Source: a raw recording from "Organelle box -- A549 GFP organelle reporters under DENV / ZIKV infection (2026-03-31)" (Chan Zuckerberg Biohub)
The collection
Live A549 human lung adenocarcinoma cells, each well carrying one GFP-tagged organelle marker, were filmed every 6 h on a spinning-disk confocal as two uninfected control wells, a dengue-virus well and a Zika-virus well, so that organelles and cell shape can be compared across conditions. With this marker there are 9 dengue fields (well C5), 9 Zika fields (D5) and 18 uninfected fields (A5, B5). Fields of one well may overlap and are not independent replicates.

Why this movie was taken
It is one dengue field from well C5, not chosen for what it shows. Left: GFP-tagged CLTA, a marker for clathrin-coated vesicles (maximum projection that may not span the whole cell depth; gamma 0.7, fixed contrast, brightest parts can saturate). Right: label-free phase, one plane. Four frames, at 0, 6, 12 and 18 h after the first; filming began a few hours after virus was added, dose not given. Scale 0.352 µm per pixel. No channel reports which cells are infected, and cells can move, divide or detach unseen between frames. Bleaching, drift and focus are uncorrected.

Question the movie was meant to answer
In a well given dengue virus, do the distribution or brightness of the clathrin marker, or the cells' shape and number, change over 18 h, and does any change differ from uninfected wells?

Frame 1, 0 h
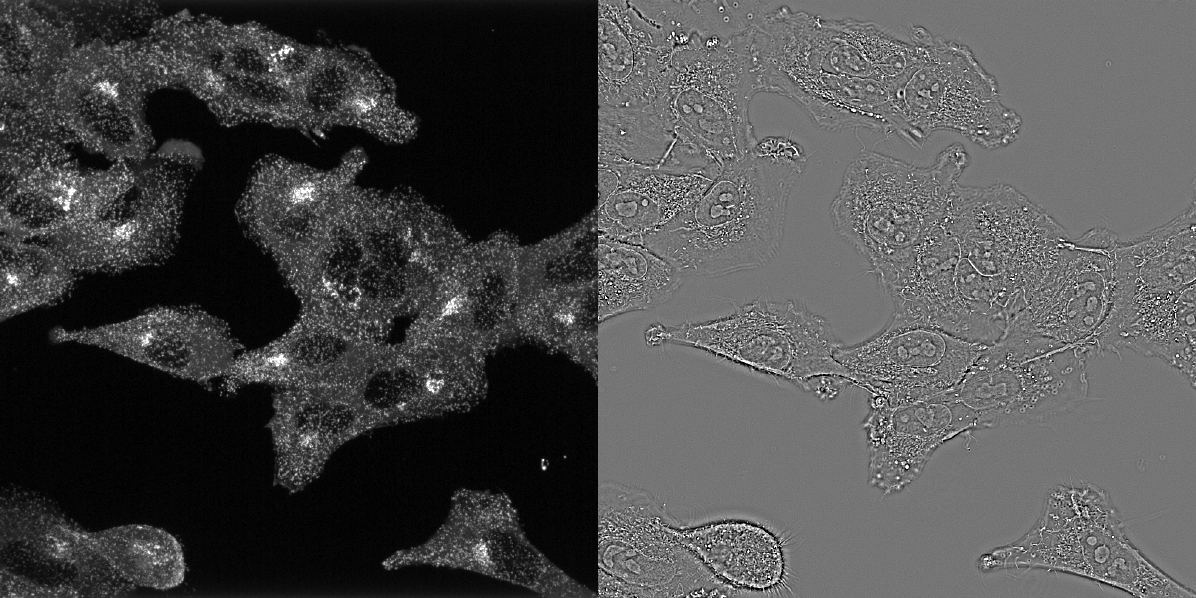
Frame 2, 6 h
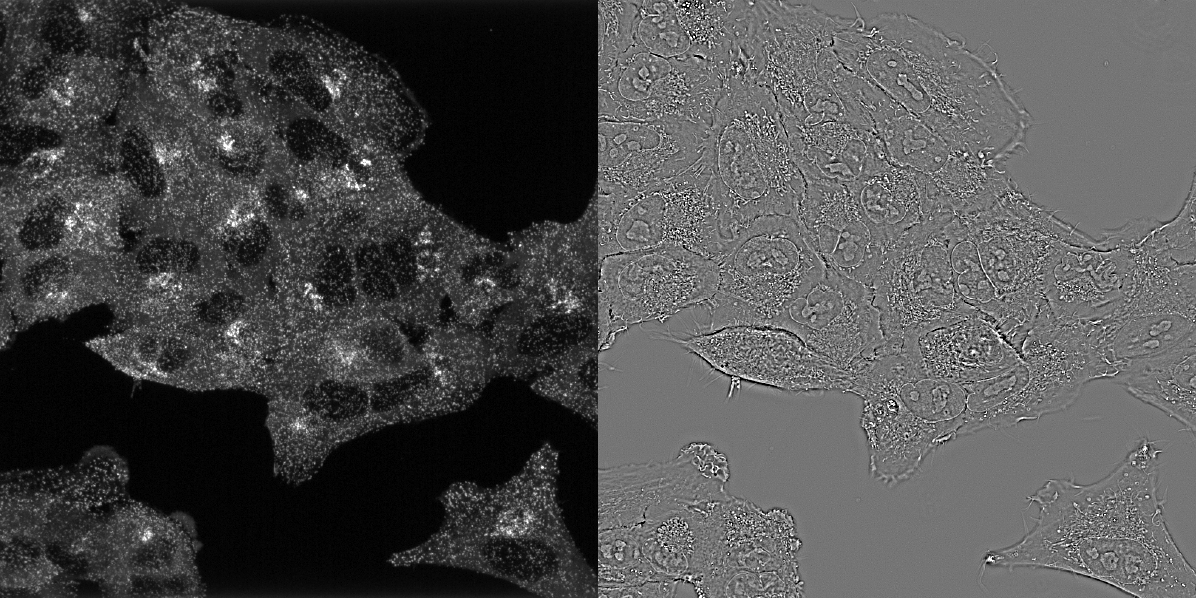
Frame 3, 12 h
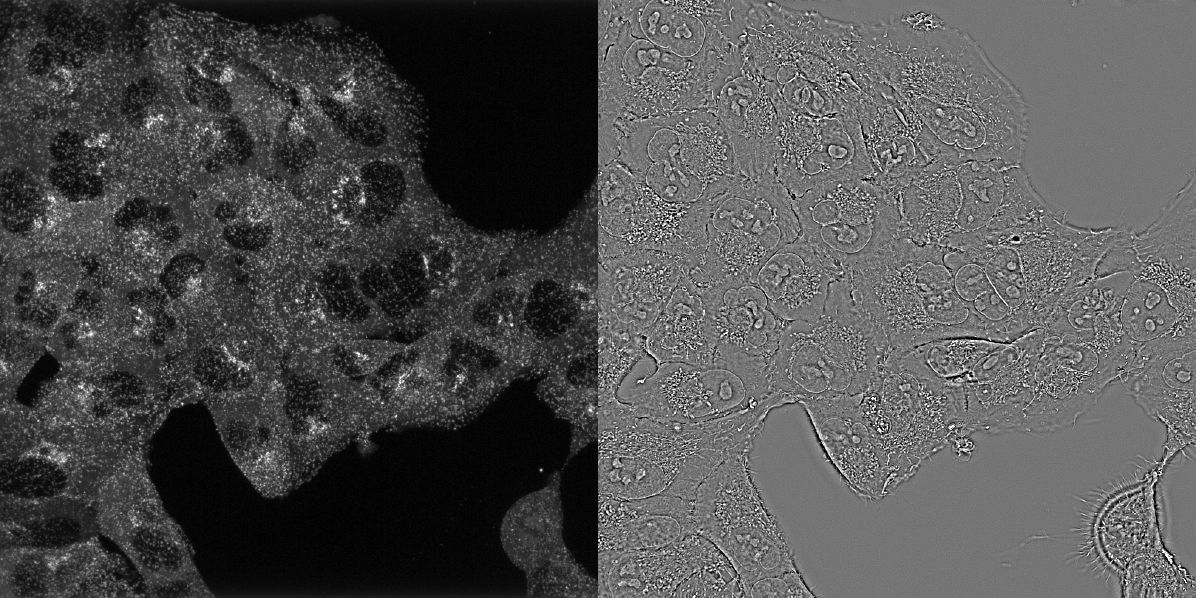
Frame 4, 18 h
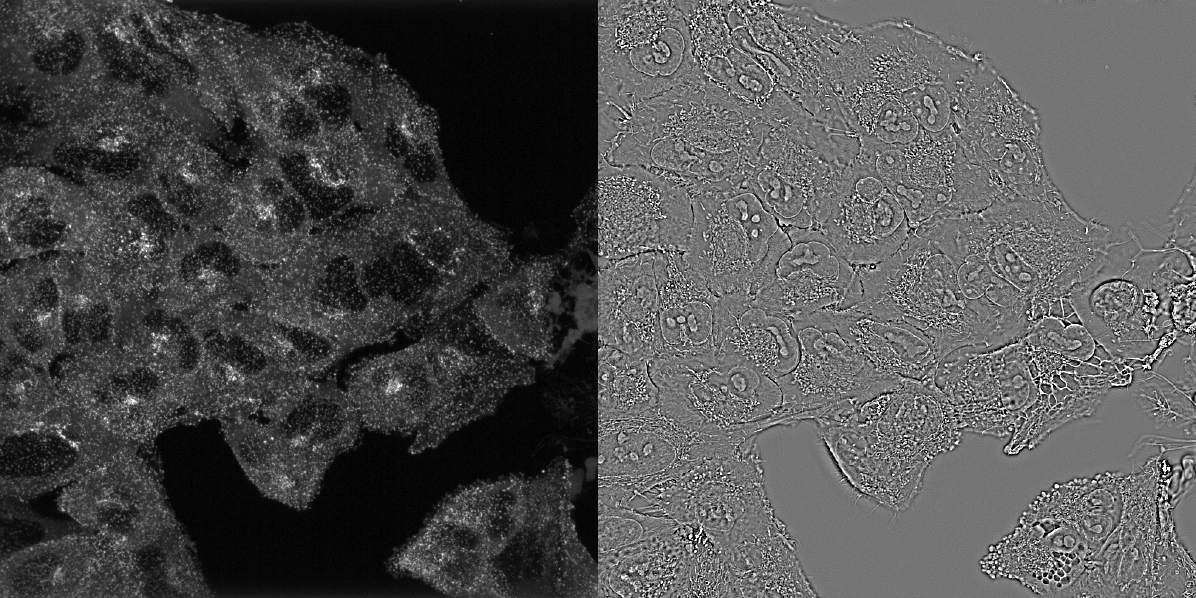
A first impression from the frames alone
Juxtanuclear clathrin clusters loosen and dim while peripheral puncta persist. Frames: compact, near-saturated clusters beside nuclei at 0 h become looser patches of separable puncta by 12 to 18 h, while puncta across the rest of the cells remain. The earlier measurements put the brightest clusters about 37% down by 18 h, against 18 to 19% in three uninfected fields, with a similar fall in mean signal. Known: clathrin with AP-1 and GGA adaptors works at the trans-Golgi and endosomes, and dengue uses the secretory pathway to mature and leave. Inference: coats may be lost selectively from the trans-Golgi or recycling endosomes, or those organelles may be dispersing. Cell flattening, focus and differences between wells remain live alternatives.

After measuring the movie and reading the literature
Clathrin fades beside the nucleus in virus wells
In three fields from wells given dengue or Zika virus, the bright clathrin patch beside the nucleus lost about a third of its brightness over 18 hours relative to clathrin spots elsewhere in the cells, while in three uninfected fields it nearly kept pace; whether infection is the cause is untested.

What cannot be tested here comes first: which cells are infected, which organelle the patch is, and whether a second dengue or Zika well would do the same. The cause is therefore inferred.

Clathrin in these A549 cells sits in fine spots all over the cell and in a bright patch beside the nucleus. By established knowledge the patch is mostly trans-Golgi and recycling endosomes. The first reader saw it loosen and dim in a dengue well.

The dimming is real and exceeds that of controls. Cluster brightness about halves by 18 h in 3 of 3 virus fields (two dengue, one Zika) and falls by a quarter to a third in 3 of 3 uninfected fields. Peripheral spots dim by about a fifth to a quarter in all six. Relative to those spots the patch keeps 0.64-0.67 with virus and 0.93-0.97 without. Changes of selection rule, puncta reference, saturation cap or image quadrant do not make the groups overlap. Clusters above twice puncta brightness go from 35 to 10 with virus and from 37 to 42 without.

Not everything agrees. Contrast to the field median, and area above twice that median, do not separate the groups, nor does cluster contrast with the loosest selection. Some 12 h comparisons overlap. The puncta-referenced ratio was adopted after seeing those.

Loosening is not confirmed in the main movie: its clusters are no wider, by a measure that detects simulated scattering. DENV_5 and Zika hint at some spreading, and late clusters are faint and mixed with false picks. Coat loss and dispersal therefore both stay open. The stated similar fall in mean signal is not seen: about 10% in main and in controls.

Could the data handling produce it? Fixed contrast and gamma apply to all movies, and saturation only hides part of the fall. The maximum projection may miss upper clusters; a change in cluster height in the virus wells alone could dim the patch and not the spots. Matched puncta argue against a general focus loss but do not exclude this.

The first reader's selective loss survives as an observation in these fields, not as a mechanism. It is not specific to dengue. Some virus-well cells look vacuolated or collapsed by 18 h, so stress could be the route, and a plate effect remains live.

Nearest in print, hepatitis C virus disperses TGN46 and AP1, and dengue and Zika disperse GM130 by 48 h. Live clathrin falling at this pool was not found in my searches: a new case of a known kind. The deciding test is this ratio, fixed in advance, over all 36 fields and replicate wells, with TGN46, AP-1 and a viral antigen in full-depth stacks.

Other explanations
1. Well or plate-position difference (medium, inoculum carry-over, temperature, imaging order). For: one well per virus, no mock-inoculum well described. Against: both virus wells change, both control wells do not, baselines similar. Untested. About 25%.

2. General stress, interferon response or early death as the route, within or outside infection. For: vacuolated, rounded or collapsed cells at 18 h in main and ZIKV_5. Against: most cells in main still look intact. Cannot be separated here. About 30% as the route.

3. Golgi dispersal rather than coat loss. For: published dispersal in dengue and Zika (PMC8648732); hints of spreading in DENV_5 and ZIKV_5. Against: none in the main movie. About as likely as coat loss.

4. Focus, flattening or a projection that misses upper clusters. For: puncta may lie lower than the patch, so a change in cluster height could dim it alone. Against: puncta contrast and density change as in controls; interior and edge clusters agree. About 12%.

5. Bleaching or expression drift. Explains the shared puncta dimming of about a fifth to a quarter, not the excess. Under 5%.

6. Cell size or number biasing cluster choice. Fixed-number sampling gives the same separation, but nuclear segmentation failed, so per-nucleus values are missing. About 5%.

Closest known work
Nearest opened: PMC4984645 (passages read). In hepatitis C virus-infected Huh7 cells, TGN46 and the clathrin adaptor AP1 lose their perinuclear pattern and disperse, driven by NS2 with active replication. Same: trans-Golgi clathrin-adaptor pattern lost, family Flaviviridae. Differs: other virus and cell, fixed cells, adaptor not clathrin, dispersal toward lipid droplets.

PMC8648732 (passages read): dengue and Zika at 48 h disperse GM130 and trigger Golgi stress. Same: both viruses, perinuclear Golgi pattern lost. Differs: cis-Golgi, fixed, later, no clathrin.

PMC9133654 (passages read): trans-Golgi clathrin adaptor CLINT1 binds NS3 and travels with dengue capsid. Differs: no change of clathrin distribution in the passages read.

PMC8699624 (abstract only): Zika reorganises microtubules and organising centres, a possible route. PMC7259798 (abstract only): Rickettsia fragments the trans-Golgi.

Left as new: live clathrin light chain falling selectively at the juxtanuclear pool, alike in a dengue and a Zika well, within 18 h of filming.

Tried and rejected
Nuclear segmentation from dark holes failed on overlay, so per-nucleus values were dropped. Raw 99th percentile of pixels is dominated by puncta and falls almost equally in all wells. Contrast to the field median, area above twice the median, and cluster/local background with the loosest selection did not separate the groups; the puncta-referenced ratio was adopted after seeing these, so it was not chosen in advance. A check also read a folder (other3) that I had not opened and labelled it wrongly as uninfected2_4; it is unverified and excluded from every count. Simulated zoom, blur, dimming and scattering checked the metrics: pure dimming leaves contrast and compactness unchanged, scattering changes both. The claim that clusters become looser was not upheld. My first draft said the change was coat loss rather than loosening and already clear at 12 h; both were withdrawn after recheck.

